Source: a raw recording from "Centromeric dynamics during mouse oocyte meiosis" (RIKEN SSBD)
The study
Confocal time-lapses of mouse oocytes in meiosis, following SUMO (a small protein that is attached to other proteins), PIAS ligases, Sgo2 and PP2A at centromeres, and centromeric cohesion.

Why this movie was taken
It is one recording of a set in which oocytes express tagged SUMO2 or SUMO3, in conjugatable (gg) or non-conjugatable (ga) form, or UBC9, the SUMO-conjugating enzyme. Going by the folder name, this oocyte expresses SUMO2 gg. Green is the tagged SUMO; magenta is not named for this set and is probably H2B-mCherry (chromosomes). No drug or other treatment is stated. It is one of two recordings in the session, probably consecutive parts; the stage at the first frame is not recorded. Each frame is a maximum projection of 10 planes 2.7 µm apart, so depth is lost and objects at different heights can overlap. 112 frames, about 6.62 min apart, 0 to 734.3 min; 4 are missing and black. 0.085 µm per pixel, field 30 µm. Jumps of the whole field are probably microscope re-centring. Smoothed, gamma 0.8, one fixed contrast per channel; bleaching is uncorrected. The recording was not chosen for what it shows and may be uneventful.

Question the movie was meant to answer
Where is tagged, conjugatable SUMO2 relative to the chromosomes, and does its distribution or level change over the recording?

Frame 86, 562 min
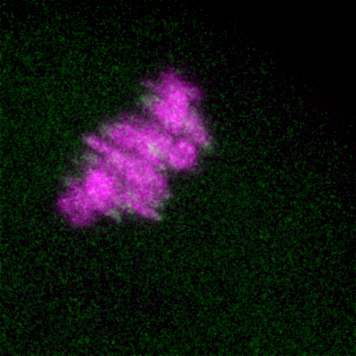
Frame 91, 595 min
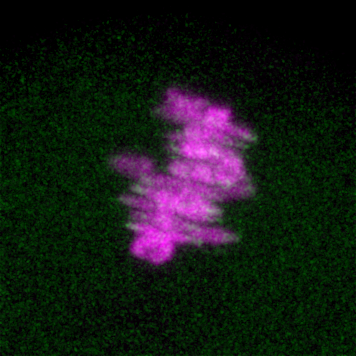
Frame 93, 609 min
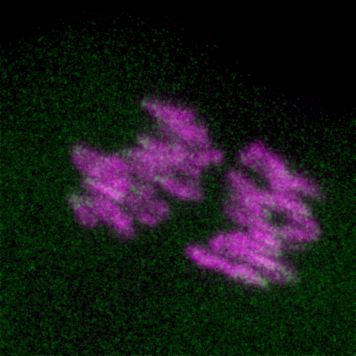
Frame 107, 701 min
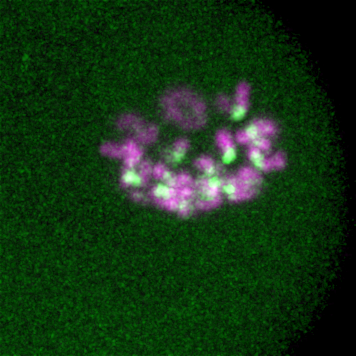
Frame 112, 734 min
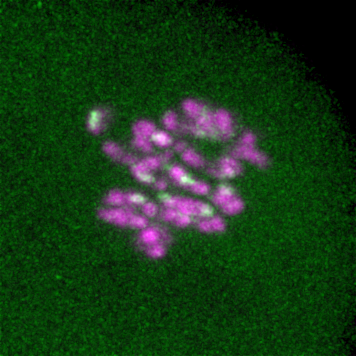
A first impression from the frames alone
Burst of SUMO2 at chromosome ends between the two divisions, then loss as dyads orient. SUMO2 first lines the inward, probably poleward, face of the compact set (648-668 min), then forms very bright foci capping chromosome ends (688-708 min). By 734 min these have lost more than half their brightness. Cytoplasmic SUMO2 stays roughly steady after 701 min, so the fade is not simply dimming of the whole channel. Centromeric cohesin and its protection must survive this interval (established). Inference: transient SUMO conjugation could mark pericentromeres during the low-CDK1 window or before kinetochores reattach. The sibling oocyte reportedly repeats the burst.

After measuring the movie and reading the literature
SUMO brightens on egg chromosomes between two divisions
In both mouse eggs followed through the first division, the small tag protein SUMO2 gathered in bright spots on the chromosomes over the next hour or so and then faded, which is very likely the behaviour that the study behind these movies set out to show.

Cause and function are untested here: no movie has a centromere marker, a CDK1 or attachment readout, or a SUMO2 ga oocyte at this stage. What can be seen is where SUMO2 goes after the first meiotic division, when an egg must keep sister chromatids joined until the second.

In 2 of 2 oocytes expressing conjugatable SUMO2 and followed through this stage, the protein builds up on the chromosomes after anaphase, resolves into bright foci and fades. In the main movie it first favours the side of the compact set facing away from the polar body, its centroid 0.4-0.55 um from that of the DNA. As the mass opens, 13-15 foci appear, with contrast up to about 11 times background. In 1 of 1 oocyte with non-conjugatable SUMO3, no enrichment appears through the same stages, at a noise level that would have revealed foci as strong as the sibling's. That favours conjugation, though the control is the other paralogue.

Several measurements limit the first reading. Only 18 of 27 scorable focus observations lie at chromosome ends, and 44 more are buried in overlap. The rise begins in metaphase I in the main movie. The fade is 74% by median but 36-49% for the brightest pixels, which partly recover in the last frame; H2B dips mid-fade; cytoplasmic SUMO2 rises. A maximum projection does not sum planes, so it cannot make foci by stacking, but it can misplace them along a chromosome.

The fade does not simply follow orientation. In the sibling, foci halve before chromosomes become parallel; in the main movie the overall signal drops first but the foci fade across that moment. Precedence for foci is thus clear in 1 of 2.

Position near centromeres is inferred from mouse telocentric chromosomes and the poleward shift. The nearest paper I opened, PMC12436617, cites Ding et al. 2018 on the post-anaphase SUMO pathway and says SUMO and PIAS are required for pericentromeric cohesin after anaphase I, targets unknown. That cited study is very likely the source of these movies, but the record names no paper and I could not open it. Fixed staining elsewhere places endogenous SUMO-2/3 on chromosomes at metaphase I, anaphase I and metaphase II and skips telophase I.

Verdict: a real event, repeated in 1 of 1 testable sibling, and almost certainly the source study's own subject. The timing of the fade might be left as new, but two oocytes cannot establish it or its cause.

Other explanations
1. Compaction or overlap of a uniform coat (0.08). For: in frames 98-102 of the main movie and 76-80 of L21 SUMO follows H2B (correlation 0.77-0.85 and 0.65-0.83), so the early diffuse phase may be partly this. Against: foci strengthen after the mass opens, correlation falls to 0.54 by frame 107, and SUMO3 ga shows nothing in a similarly compact mass.

2. Projection, display, focus or bleaching artefact (0.02). A maximum projection takes the brightest plane and does not sum, so stacking cannot by itself make brighter foci; it can put an out-of-plane focus on a chromosome end or hide its position, which weakens the end claim. Rising cytoplasm and a sibling repeat argue against bleaching or display. The H2B dip at frame 109 means some focus or scatter effect is possible in the fade, but it is far smaller than the SUMO drop.

3. General recovery of SUMO conjugation or tagged protein at M-phase exit (0.07). For: cytoplasm climbs 12.6 -> 45. Against: chromosome signal falls while cytoplasm still rises.

4. Another chromosome-end structure, such as telomeres (0.03). Not excluded by pixels; poleward shift disfavours it.

5. For the fade only: loss caused by orientation or tension. In L21 the top foci halve (77 -> 39, frames 83-85) before coherence rises at frame 87. In the main movie the median falls first but the foci fade across the jump at frame 110. So precedence is clear for foci in 1 of 2 oocytes; a contribution of orientation in the other is not excluded.

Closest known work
Nearest opened: PMC12436617. Citing Ding 2018, it states that the SUMO pathway and PIAS are required for pericentromeric cohesin after anaphase I, targets unknown. Same: organism, interval, pathway. Differs: about separase control, no SUMO imaging in the passages read.

Ding et al. 2018 (no PMC copy found, not opened). Probably the source of these movies. What may be left as new is only the timing of the fade, and that is unverified.

PMC11496499 (opened). Endogenous SUMO-2/3 on chromosomes at pre-MI, MI and anaphase I, and on arms at MII. Same protein and cell; skips telophase I and describes no burst. The MII arm signal differs from the focal signal here.

PMC9194678 (opened). SUMO at pericentromeric heterochromatin in prophase oocytes and around MII chromosomes; telophase I not described in passages read.

PMC6679583 (search abstract only). SUMO in C. elegans oocyte anaphase; other organism and site.

PMC8629431, PMC8013787, PMC7617652 (opened). Cohesion protection; no relevant SUMO passage found.

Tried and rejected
- Bleaching, defocus, display scaling: rejected as main cause from cytoplasm and H2B traces; H2B dips to 98 at frame 109.
- Saturation: present in frames 104-107, so the fade is given by several measures.
- My earlier claim that the fade precedes orientation in both oocytes: narrowed after; for foci it holds in 1 of 2.
- My earlier by-eye claim that foci sit at one end: counted in a check. Main frames 104-108: 18 end, 9 mid/contact, 44 unscorable. L21 frames 81 and 83-87: 26 end, 13 mid/contact, 38 unscorable (cortical bright body may add some).
- 'Only between the divisions': rejected for the main movie, where the rise starts in metaphase I; in L21 the early rise is small (0.2 to 4.0, frames 61-69).
- L21 frames 84-88 upper percentiles: not used where a very bright cortical body overlaps the area.
- Session '2' recordings: precede session '1', cannot extend the fade.
- Tests that could not be run: centromere marker, SUMO2 ga at this stage, CDK1 reporter, nocodazole, SUMO E1 inhibition.

